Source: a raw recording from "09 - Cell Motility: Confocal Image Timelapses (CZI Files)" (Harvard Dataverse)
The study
Live cells carrying a constitutive red reporter were imaged hourly in hydrogels (3D culture inferred) in four sessions. Conditions are Control, Stiff and CondMed (inferred: untreated, gel stiffening, conditioned medium), each with three gels and three fields per gel. Species, cell type and gel composition are not stated.

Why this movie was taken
It is one routine recording from a set made to track cell motility, here Control, gel 1, field 1, in the last session. Left (grey): red reporter, maximum projection of 27 confocal planes (nominal step 5.67 µm), 10x/0.30. Right: the same signal in red over brightfield (grey, middle plane only), used to track gel drift. The field is 639 µm wide; 10 frames, 1 h apart, labelled hours 65-74 (possibly up to 1 h earlier; hour 0 is undefined). Drift is uncorrected, so motion shared by the whole field is gel or stage drift. Projection hides depth, and cells may brighten or fade by entering or leaving the imaged depth. Contrast is fixed within the movie and the brightest parts saturate. Lack of red does not mean lack of reporter. Large round outlines in brightfield are unidentified.

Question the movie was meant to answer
What do individual cells in a control hydrogel do in position and shape over these hours, apart from any drift of the gel?

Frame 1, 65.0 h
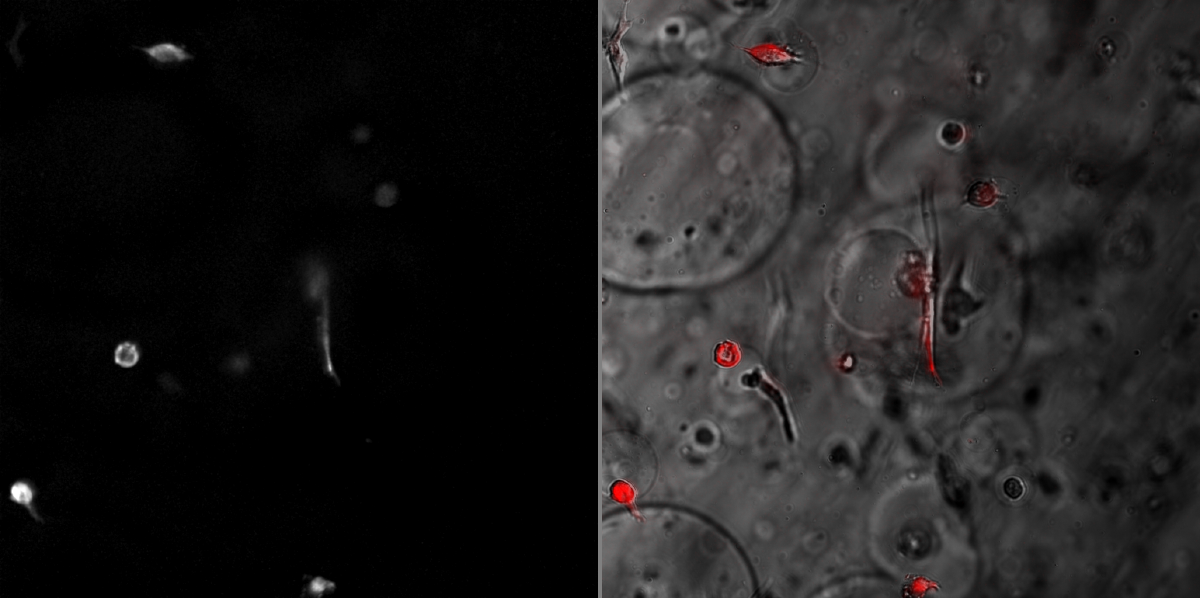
The cells are living singly and well apart, probably within a hydrogel network, and their constitutive red reporter marks cell bodies and extensions without reporting any particular activity. In other 3D gels, cells move by extending actin-rich protrusions, gripping the matrix through adhesions such as integrins and pulling the body forward with actomyosin. Dense networks can require proteolysis or squeezing through gaps, while weakly adherent cells stay round. Hourly imaging will test which cells in this untreated gel reshape or travel relative to their neighbours and the gel, rather than drifting with it.

At 65 h the population is already mixed in shape. One cell is a tapered spindle, another, near the left edge, has a compact body with a single tail, and a dimmer cell near the upper centre has a compact body with a fine point at each end. Near the centre, a process over 100 µm long narrows to a fine tip beside a dimmer rounded body; whether these are one cell or two overlapping in depth is unclear. The process also gives off a much finer side branch about 40 µm long, seen in brightfield but almost without reporter, so the cell already probes two directions. A smooth, round cell with a bright rim has no evident protrusion, so it may be unspread, rounding for division or dying. Beside it, a bent, rod-like, probable cell has little reporter signal, so brightness does not identify every cell. Polarised shapes suggest adhesion and traction, but one frame cannot show movement.

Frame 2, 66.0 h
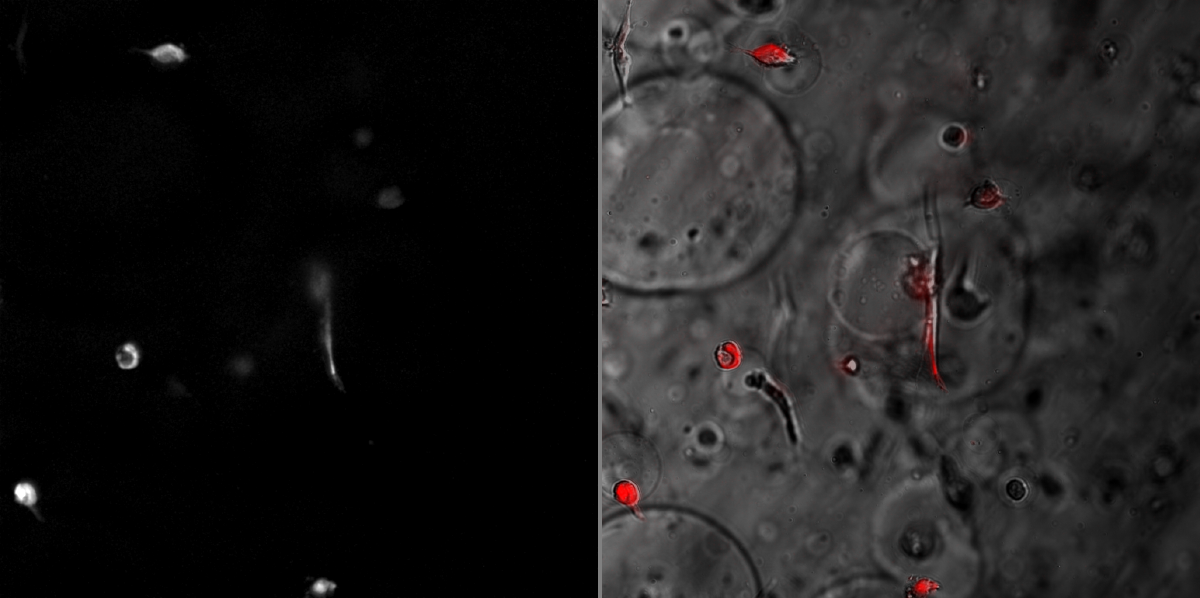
Over this hour the cells mainly remodel where they are rather than travel. Gel features and cells share a drift of about 4 µm, and most cell displacement is close to that. Against this background, the spindle cell's thin process is somewhat longer, while its opposite end has become blunter. The cell with a single tail has a slightly shorter tail. Beside the long central process, a dark, angular, probable cell with no evident reporter draws in a lobe some 15-20 µm across and becomes a rounder body, keeping its points on other sides. Local actin-driven extension and actomyosin retraction probably underlie these changes, although tilting in depth could mimic them.

The unspread round cell remains round, with no furrow or protrusion. Its reporter is now concentrated on one side around an eccentric dim region, perhaps a nucleus or vacuole, so its contents have rearranged or the cell has rotated. Division and death both remain open. The upper-central cell's reporter outline looks more angular, but its body already had a point at each end an hour ago, so this is a small shift of contents rather than the start of spreading. The long central process and its fine side branch persist, and any advance of the main tip beyond drift is only a few micrometres, consistent with stable anchorage.

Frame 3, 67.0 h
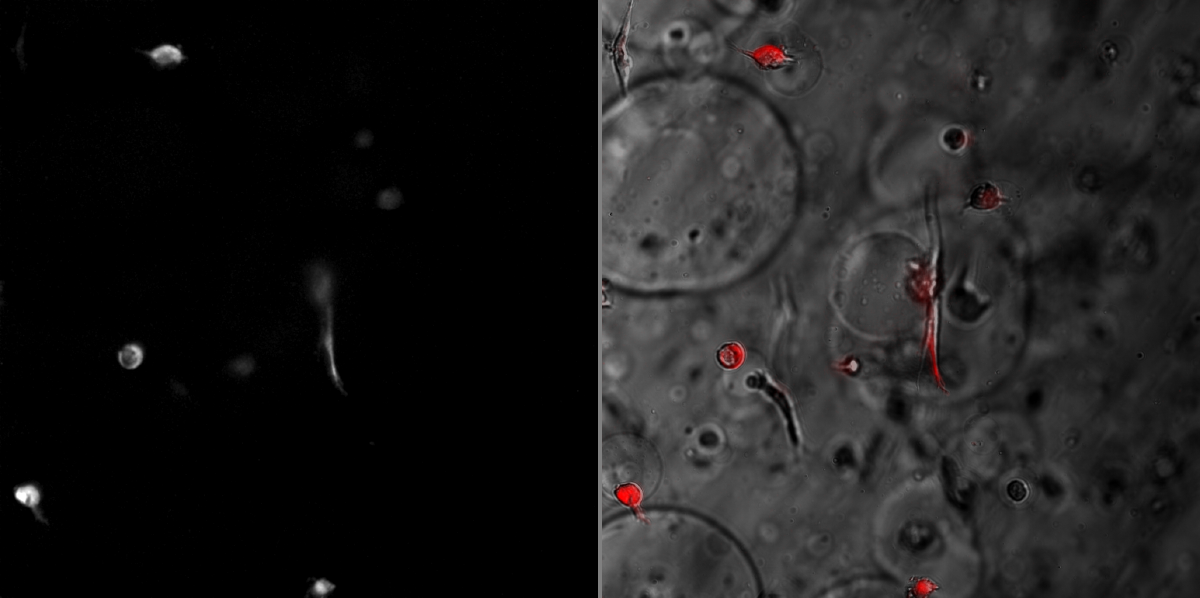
Most cells stay anchored and keep reshaping without net travel: after allowing for a gel drift of about 2 µm, no cell clearly changes place. The spindle cell has shortened, with its thin process drawn back slightly and its opposite end less tapered, so the extension in the previous hour was not sustained. The cell at the lower edge has also become more compact as its pointed end draws in. Probe-and-retract cycles, driven by actin growth and actomyosin tension, would explain this, though tilting in depth remains possible. The single-tailed cell keeps its tail while its body becomes more angular.

The unspread cell is still round after at least two hours. Its reporter has spread from one side into a thinner rim with a gap, showing that its contents or orientation remain labile. The lack of a furrow makes ordinary mitotic rounding somewhat less likely, but does not settle its fate. The upper-central cell keeps its short points without elongating. The long central process remains extended, and reporter-bearing cytoplasm now thickens the shaft at the base of its fine side branch and enters the branch's first few micrometres, so cell contents are gathering where the branch leaves the shaft.

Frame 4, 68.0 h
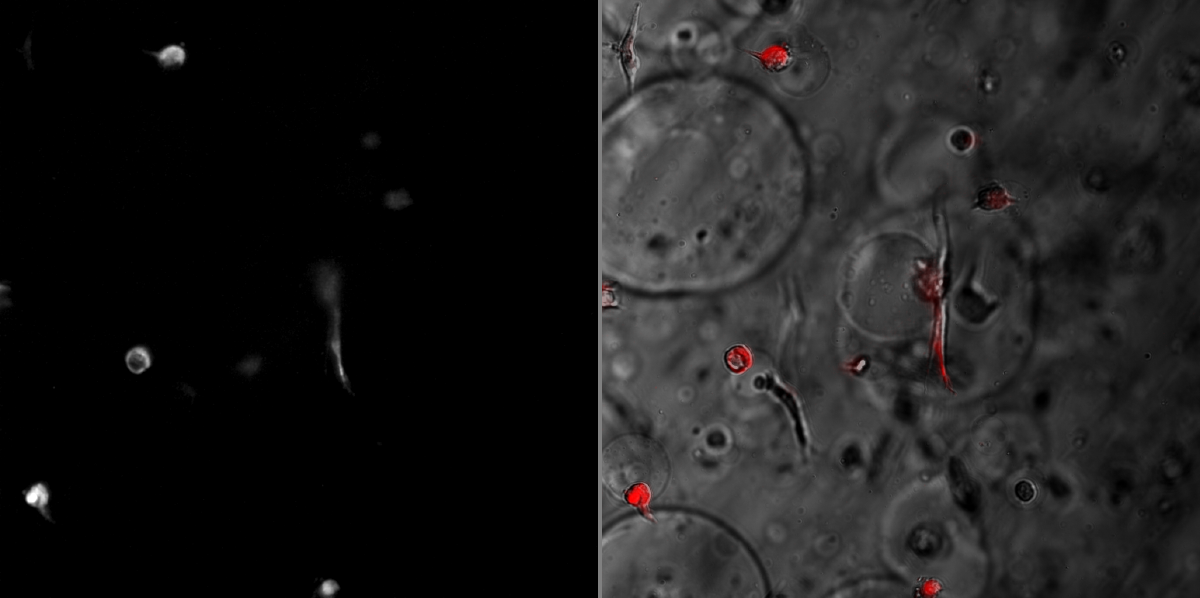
Gel features shift by about 8 µm this hour, and most cells shift with them, so the population again reshapes more than it travels. The spindle cell has lost the taper at one end and kept the thin process at the other, leaving a teardrop; its body moves about 3 µm toward the process that is held. Actomyosin retraction at the less anchored end is a likely cause, though tilting could contribute. The lower-edge cell follows the same course and has drawn in most of its pointed end. In the single-tailed cell, the tail tip roughly keeps pace with the gel while the body shifts by about 2-3 µm, consistent with pivoting on an anchored tail, but near the measurement limit.

The long central process still has its fine side branch, and reporter now runs about 20 µm along it from the swelling at its base, so the branch is part of the reporter-bearing cell. The upper-central cell's body becomes slightly flatter between the points it has had throughout, which is tension or tilting rather than clear new spreading.

The unspread cell stays round, its reporter now a more complete rim around a dim interior; three hours without a furrow makes ordinary mitotic rounding less likely still. The rod-like cell holds its shape. The signal at the left edge is mainly drift bringing a cell into view.

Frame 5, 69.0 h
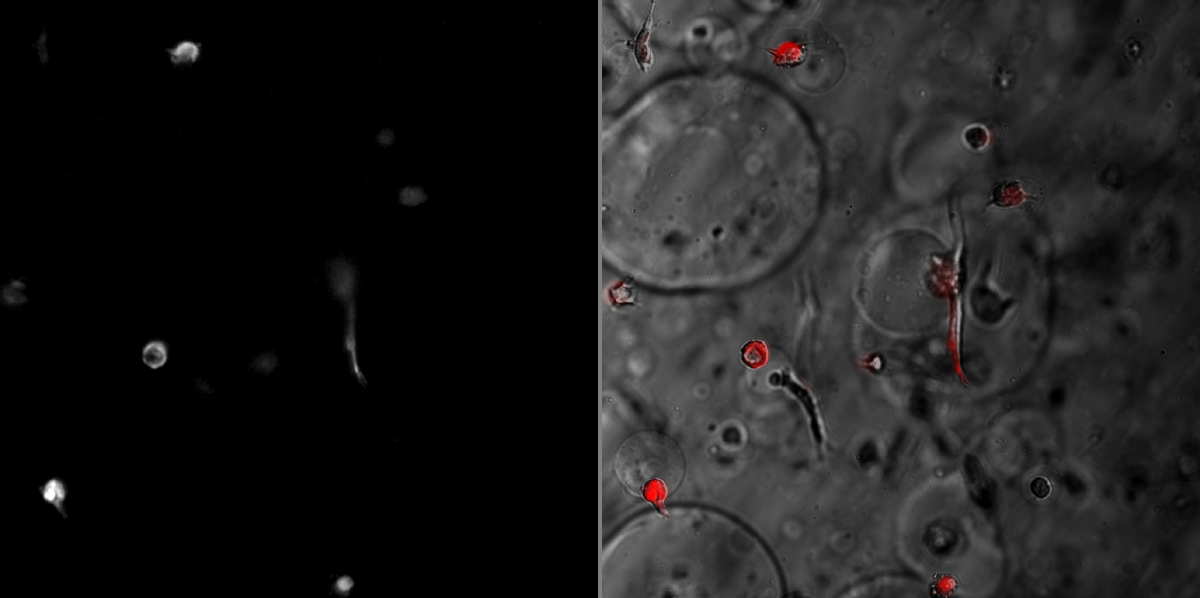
Retraction dominates this hour in several cells, while the gel jumps by about 17 µm and the cells largely ride along. The long central process loses its fine side branch: the strand, about 40 µm long an hour ago, is gone from both reporter and brightfield, leaving only a blunt swelling where it left the shaft, and the main tip falls back by about 4 µm. The spindle cell has lost most of its remaining thin process, turning from a teardrop into a compact, angular body with short points. The elongated cell at the upper left has withdrawn the process at one end by about 20 µm while keeping the one at the other. Adhesion release followed by actomyosin contraction would explain all three. The branch could also have thinned below visibility, and because brightfield samples only one plane, tilting could hide the upper-left cell's process.

The upper-central cell keeps its pointed, angular outline. The single-tailed cell rounds its body, and its tail tip falls a few micrometres short of the gel's movement, which weakens the earlier idea of pivoting on an anchored tail. The cell brought in by drift at the left edge has short points. The unspread cell remains round after four hours without a furrow, and the rod-like cell is unchanged.

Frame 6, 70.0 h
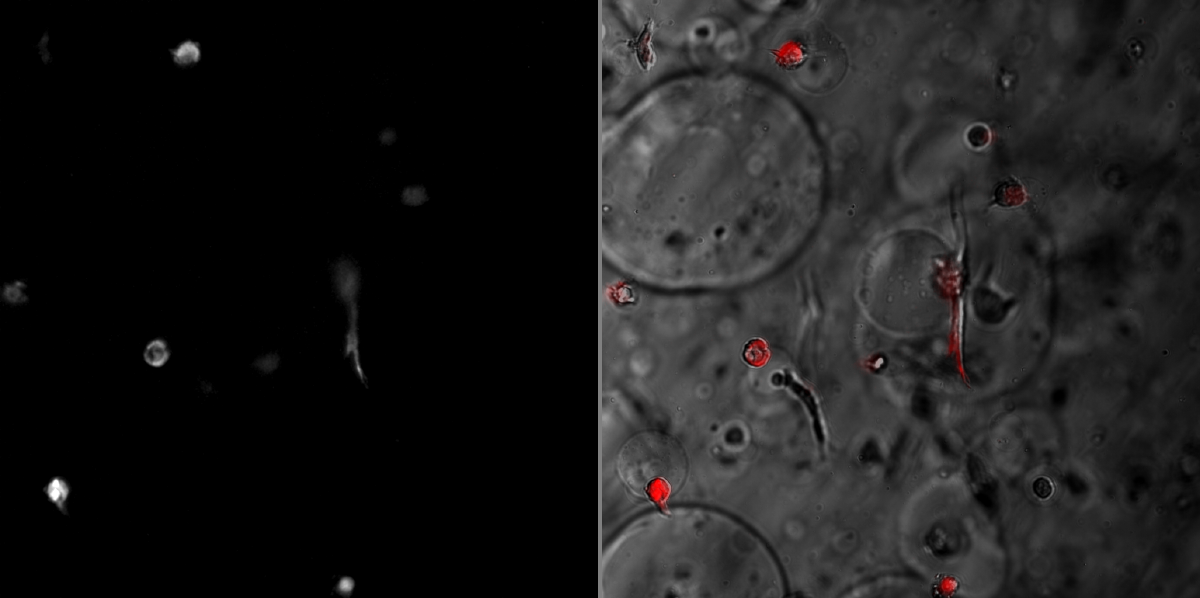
Retraction continues in several cells, now with little gel drift (about 2-3 µm), while the long central process begins to branch again. From the swelling left by its lost side branch, the process puts out a short, thick stub of about 5-10 µm, full of reporter, while its main tip stays where it was. Actin assembly restarting at a site that had already held a branch would explain this.

The elongated cell at the upper left has pulled in its remaining long, thin process by roughly 20 µm, leaving a shorter, irregular body in nearly the same place. Adhesion release and actomyosin contraction probably drive this without moving the body, though the process could have thinned or tilted out of the brightfield plane.

The upper-central cell draws in its fine point on one side by several micrometres while keeping the process on the other. The left-edge cell also looks rounder, with shorter points.

The single-tailed cell keeps its tail and moves almost with the gel. The unspread cell's reporter is again redistributed, with a small dim notch at one side, but its outline stays round and shows no division furrow.

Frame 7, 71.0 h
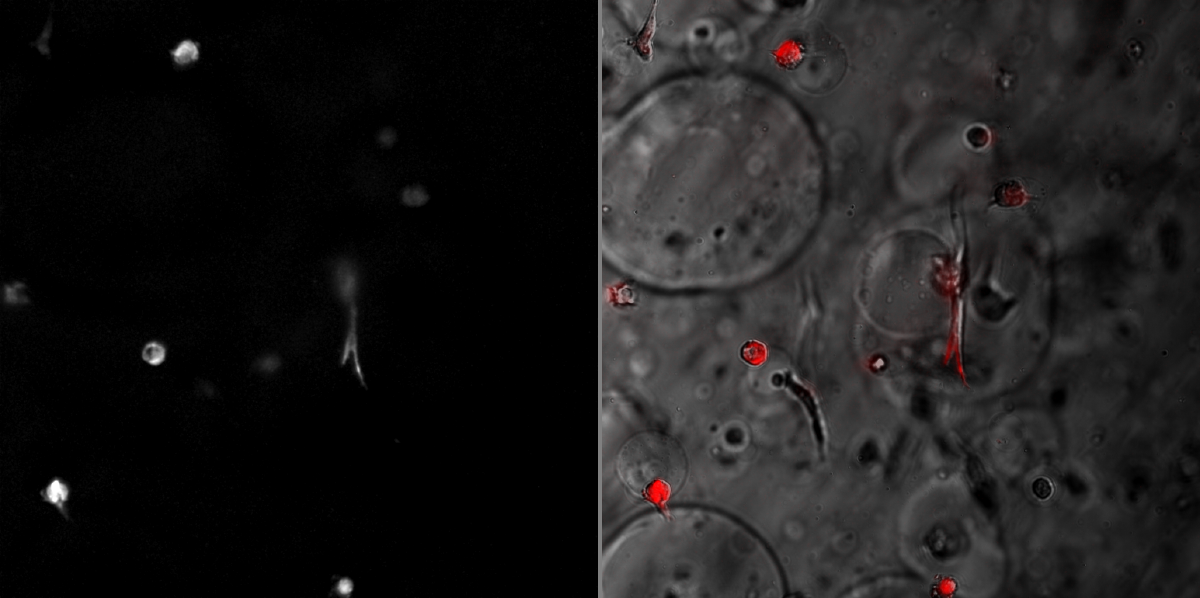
Protrusion now outweighs retraction in several cells, with almost no gel drift. The long central process is branching: its short side stub has grown by roughly 10 µm into a clear second arm, while the original tip barely moves. The arm points along the line of the finer branch that was lost at 69 h, within a few micrometres, so the cell is probably re-entering a path it had already opened or lined with adhesive material. In other work on patterned surfaces, cells leave footprints that draw them back over ground already visited (PMC8257581); whether that applies here is a guess. New actin assembly probably drives the arm, letting the cell probe a second path while keeping its first hold.

The elongated upper-left cell re-extends a thin process by at least 20 µm, to the field edge, along its former line, so that retraction was reversible. Its opposite end, which lost a process at 69 h, instead draws up by about 10 µm, and the body shifts a few micrometres toward the regrown process. The upper-central cell regains a fine point on the side where it had lost one.

The unspread cell stays furrowless and appears slightly smaller, with its dim region again eccentric. Its shift of about 3 µm is too small to call migration.

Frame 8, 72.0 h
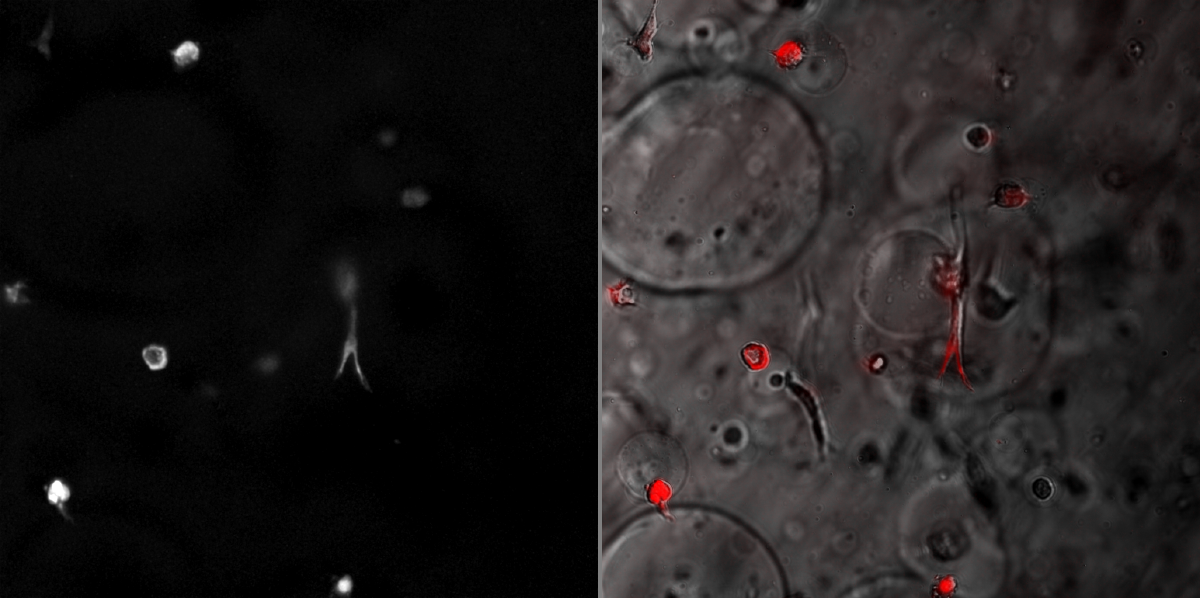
The branching process turns its second arm into a near match for the first: with almost no gel drift, the newer arm extends by about 15-20 µm, following the course of the finer branch lost at 69 h, while the older tip advances about 5 µm. The fork and dim body hold position, so growth is concentrated at the tips. Actin assembly at both tips probably drives it, with adhesions letting the fork bear opposing pulls. Both arms persist, so the cell may still be testing two paths before choosing one.

The unspread cell becomes faintly polygonal and shifts by about 4 µm. Its area rises by about a fifth, but that only restores the size it had before 71 h, so turning or a change of depth explains it as well as early spreading does. Death and prolonged mitotic arrest both remain possible. The left-edge cell regains sharper points.

The single-tailed cell bends its tail without clear travel. The rod-like cell keeps its length, but a gap opens between its blunt end and the small sphere touching it, where a short spur now stands. A higher background haze this hour makes small brightness changes unreliable.

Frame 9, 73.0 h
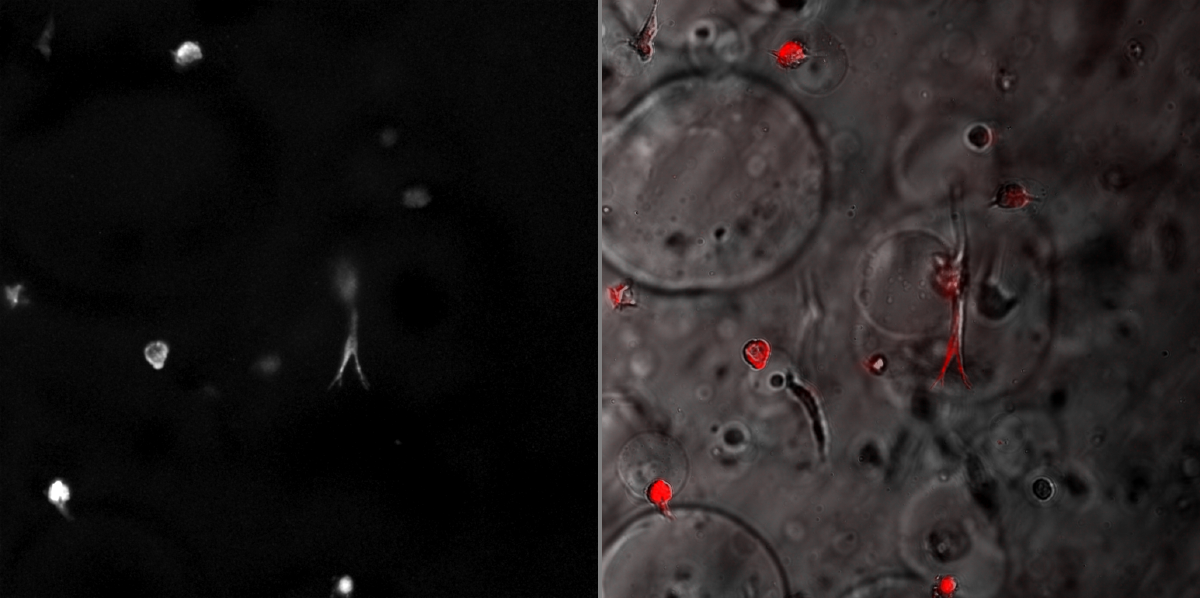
The branching process keeps exploring through its tips. With gel drift under 1 µm, the arm on the side of the unspread cell extends by roughly 10-15 µm and its end splits into two fine tips. The shorter tip keeps close to the line of the branch lost at 69 h, and the longer one strikes outward into new gel. The opposite arm stalls or pulls back by a few micrometres. The main fork stays put. Actin assembly is probably shifting toward one arm without the cell committing to it, since the other remains.

The unspread cell becomes pear-shaped, with a blunt, reporter-rich lobe at one pole, though its longest dimension stays near 31 µm. Its cortex is probably deforming, although turning could contribute, and the lobe does not sharpen into a gripping process; the faint corners seen at 72 h have softened. It could be a pressure-driven bleb or an early protrusion, so spreading is not established. Blebs occur in migrating, dividing and dying cells alike (PMC3989058), so death remains possible. There is no clear division furrow.

The single-tailed cell largely holds its tail tip, and the upper-central cell keeps fine points on both sides. None clearly travels.

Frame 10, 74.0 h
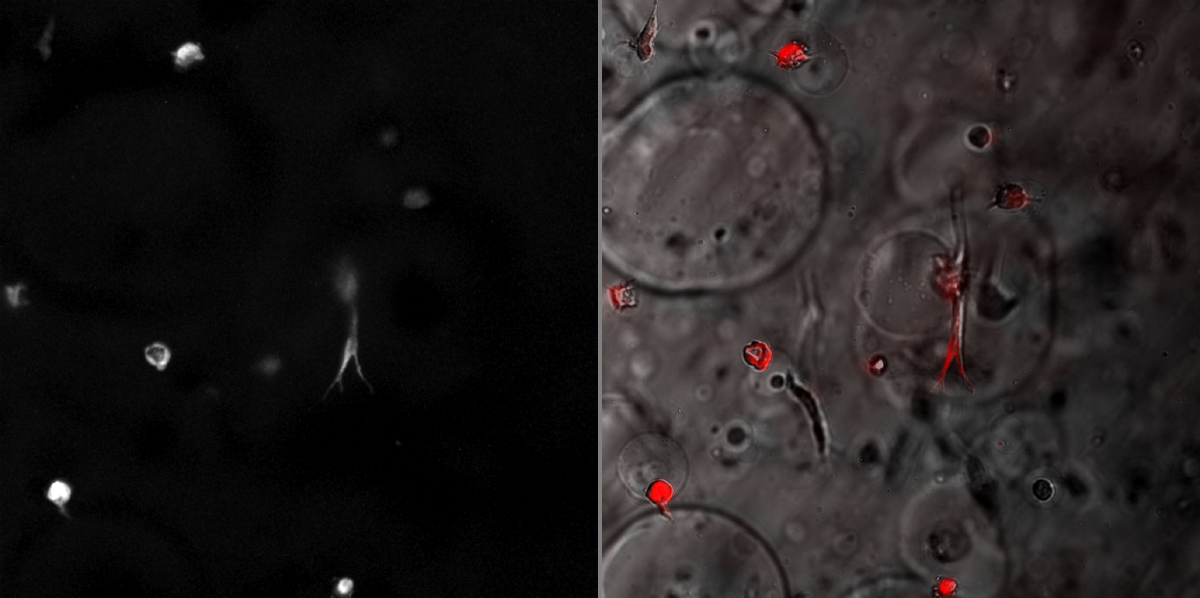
The branching process pushes out at both tips over this last hour. With gel drift under 1 µm, the arm on the unspread cell's side advances by roughly another 10 µm and its terminal split opens into two distinct branches. The opposite arm re-extends by several micrometres, so its earlier stall was temporary. The fork stays put, which fits continued tip actin assembly around a stable anchorage, with neither path chosen.

The unspread cell's body rounds up again, with its reporter in a rim around a dim interior, while the lobe narrows to a small knob on a slight neck. No pointed process has formed, so the knob looks more like a bleb than the start of spreading; the cell's fate stays open. The single-tailed cell shortens its tail slightly.

Across nine hours, these control cells repeatedly extend and retract. Beyond the gel's drift their bodies shift by about 10 µm at most: the spindle and single-tailed cell bodies creep toward the side of their process or tail, while the unspread cell wobbles by a few micrometres and ends almost where it began.

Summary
The reporter-bearing cells live singly in the gel, mostly reshaping in place through protrusion and retraction. Actin-driven extension, adhesion and actomyosin contraction probably power this; the movie shows shapes, not those molecules.

From 65 to 70 h the spindle cell shortens from about 49 to 33 µm, and it remains compact. The lower-edge cell draws in its point over the same hours. The elongated upper-left cell loses the process at one end at 69 h for good; it withdraws the other by 70 h and re-extends it by 71 h. The upper-central cell has a point at each end throughout, one of which shortens at 70 h and returns. The long central process keeps its shaft and main tip, carries a fine side branch at 65-68 h, loses it by 69 h, and from 70 h regrows a thicker arm along nearly the same line; that arm splits at 73-74 h. The unspread cell stays round until 72 h, then deforms and forms a lobe that narrows to a knob by 74 h, without a division furrow. The rod-like cell hardly changes. The gel drifts about 32 µm overall, nearly all before 70 h, carrying the cells with it.

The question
The movie answers it partly. In shape, cells extend, retract, branch or stay round; 65, 68, 69, 70, 72 and 74 h show this well. In position, most end where drift alone would put them. The spindle and single-tailed cell bodies end roughly 7-10 µm from their drift-predicted positions, less than a body length. They get there by steps of about 1-3 µm an hour, most of them before 71 h. This is modest repositioning, not sustained migration. Movement in depth, events between hourly frames and cells with little reporter remain unresolved, and so few cells cannot describe the control population.

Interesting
1. A lost branch regrows along its old line (65-74 h). The first arm, at least 40 µm long, vanishes within an hour, and its replacement follows it to within a few micrometres before one tip strikes out in a new direction. The elongated upper-left cell also re-extends along its former line. A channel opened in the gel, a strand too thin to see, or deposited adhesive material could guide the return; on patterned surfaces, cells do leave footprints that steer them back (PMC8257581). The retracing is clear, its cause a guess. Imaging F-actin, membrane and matrix every few minutes, with protease or Arp2/3 inhibition, would separate these.

2. Cell bodies shift toward held ends. The spindle's body moves about 8 µm toward its thin process by 68 h, while that process's tip stays within a few micrometres, and only then is the process withdrawn. The single-tailed body ends more nearly above its tail, whose tip largely follows the gel. Asymmetric contraction could reposition a body without migration. My confidence is moderate to low, since tilting could contribute. Drift-corrected 3D tracking with embedded beads, with and without myosin II inhibition, would test it.

3. The unspread cell deforms late (72-74 h). Its knob could be a bleb, failed spreading or early death. Deformation is clear, cause uncertain. Membrane, actin and DNA labels with a viability or caspase dye, followed longer, would separate these.

